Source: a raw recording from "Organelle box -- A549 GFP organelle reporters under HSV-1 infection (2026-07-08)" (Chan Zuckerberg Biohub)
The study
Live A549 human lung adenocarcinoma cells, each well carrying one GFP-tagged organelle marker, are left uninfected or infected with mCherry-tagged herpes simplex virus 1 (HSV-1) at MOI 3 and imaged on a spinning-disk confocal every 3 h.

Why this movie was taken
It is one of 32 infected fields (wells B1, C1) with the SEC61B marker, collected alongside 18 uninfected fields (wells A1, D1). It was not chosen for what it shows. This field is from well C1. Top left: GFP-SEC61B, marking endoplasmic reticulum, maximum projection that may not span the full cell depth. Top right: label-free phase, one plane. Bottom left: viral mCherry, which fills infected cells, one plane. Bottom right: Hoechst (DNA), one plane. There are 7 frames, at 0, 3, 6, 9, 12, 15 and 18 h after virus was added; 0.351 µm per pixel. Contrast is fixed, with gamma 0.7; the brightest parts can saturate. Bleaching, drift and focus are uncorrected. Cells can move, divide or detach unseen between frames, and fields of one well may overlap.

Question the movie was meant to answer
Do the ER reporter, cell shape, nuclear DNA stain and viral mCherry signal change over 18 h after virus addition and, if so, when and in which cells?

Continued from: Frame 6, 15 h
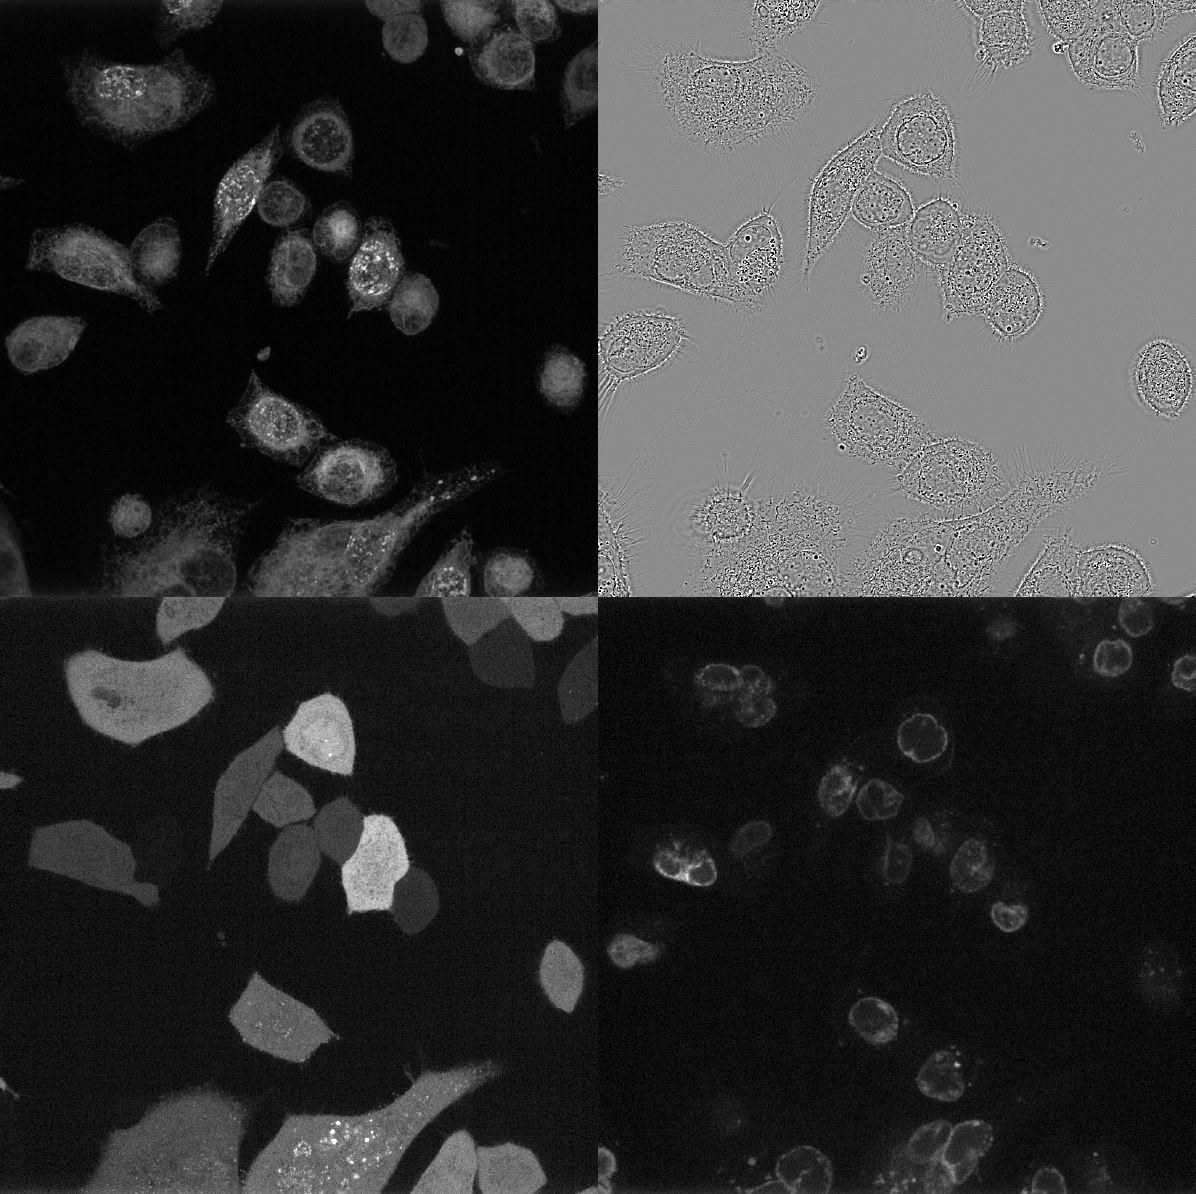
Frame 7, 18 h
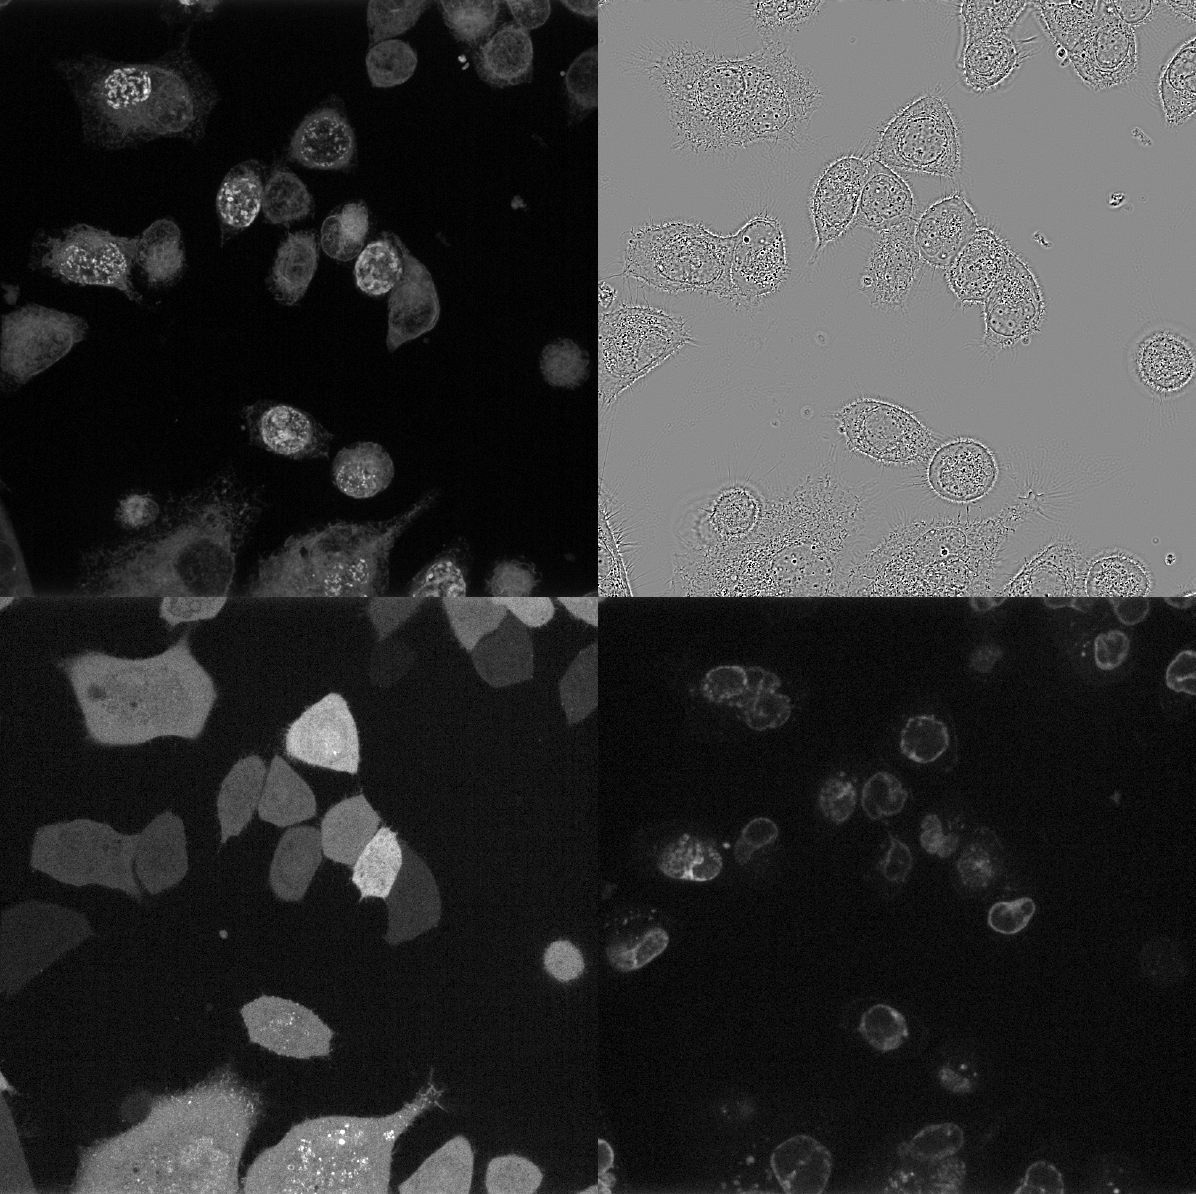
ER remodelling is intensifying as infected cells contract. Over one nucleus of the fused upper-left cell, SEC61B puncta have thickened into coarse clusters while the neighbouring nuclei are largely spared, and the dim left-hand cell has newly become punctate. The brightest central cell and the spindle have pulled into compact bodies with little peripheral mesh, so packing ER into less area explains some brightening but not the clusters in the still-spread cell. These may be ER or nuclear-membrane folds. Cells now cover only 26% of the field, while uninfected fields are nearly full.

Puncta do not simply track mCherry: the bright lower-left cell largely lacks them. Conversely, a still mCherry-negative cell above the large lower cell has rounded into a ball with puncta. Its chromatin had already moved to the nuclear rim at 15 h, so infection below reporter detection is the likeliest reading. Division is less likely, because rounded dividing cells in uninfected fields have condensed chromosomes and no such puncta; death remains possible.

Viral expression is still recruiting cells: the left-hand cell's partner has risen from a trace, the left-edge cell and the small rounded cell beside the lower-left cell are now clearly positive, and the brightest cell's upper neighbour has risen sharply. In the fused upper-left cell, by contrast, mCherry has stopped rising. Late onset could reflect slow primary infection or spread. Several nuclei keep hollow Hoechst rims.

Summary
HSV-1 depends on the nucleus for replicating its DNA and on ER-derived membranes for making glycoproteins and letting capsids leave the nucleus. At 0 h these A549 cells had textured chromatin and a lacy SEC61B network continuous with the nuclear envelope. By 3–6 h many cells had retracted, leaving fibres and gaps, before most showed any mCherry. Cell cover fell from 59% to 26% of the field over 18 h, while uninfected cells spread to 86–95%. Viral expression was a trace in two cells at 6 h, obvious in about ten at 9 h at unequal levels, then strengthened and recruited more cells through 18 h. Between 6 and 9 h two pairs of neighbours apparently fused, leaving nuclei at different stages in shared cytoplasm. Hoechst began to line the nuclear rim at 9 h and did so in many nuclei by 15 h, consistent with replication compartments displacing host chromatin (PMC6832731). SEC61B kept a mesh in most positive cells, but by 15 h it had gathered into puncta over several nuclei, which coarsened by 18 h. Cells seem to pass through related changes at different times, although mCherry level, nuclear change and ER change are only loosely coupled. Shape was less orderly still: some cells respread, and some positive cells stayed flat.

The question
Largely answered. All four readouts change. Shape changes first (3–6 h), mostly in cells not yet mCherry-positive, and reverses in a few cells but not across the field. Uninfected fields from two wells do the opposite and two other infected fields also lose cover, so retraction belongs to the infected wells, although no marker shows which early retracting cells carried virus. mCherry rises from a trace at 6 h, with cells differing in onset and level. Hoechst shifts from textured to rim-like, first in a few positive cells at 9 h and clearly in many at 15–18 h. SEC61B becomes punctate over nuclei at 15–18 h, mainly but not only in positive cells, and not in uninfected fields. The 3 h gaps blur onset and cell identity. Hoechst also dims in uninfected fields, so its chromatin pattern is stronger evidence than its intensity.

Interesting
1. Nuclei sharing one cytoplasm diverge. The broad upper-left cell and the large lower cell each appear to have fused with a smaller neighbour between 6 and 9 h. In each, SEC61B clusters later form over one nucleus, apparently the smaller partner's, and largely spare the rest (15–18 h). Viral stage may therefore belong to the nucleus rather than the cytoplasm. The asymmetry is clear; fusion is inferred from merged outlines, even mCherry and combined nuclei. Minute-scale imaging with a plasma-membrane marker would test fusion, and z-stacks with lamin, capsid and ICP8 staining would show whether the clusters are envelope folds.

2. Nuclear and ER changes can outpace the reporter. The dim left-hand cell has hollowed chromatin by 15 h, and a cell without detectable mCherry has rim-lined chromatin at 15 h and puncta at 18 h. Reporter expression may lag or be weak; dividing cells in uninfected fields do not look like this, but death is not excluded. Confidence is moderate for both; ICP4 and ICP8 staining with a death marker would help.

3. mCherry collects in bright bodies, sparsely in the large lower cell at 9 h and abundantly there by 15–18 h, and also in the compact cell above it and the lower-left cell. Lysosomal or autophagic uptake of the acid-resistant fluorophore is one possibility. The accumulation is clear, its identity a guess; LAMP1 or LC3 co-imaging and bafilomycin would test it.

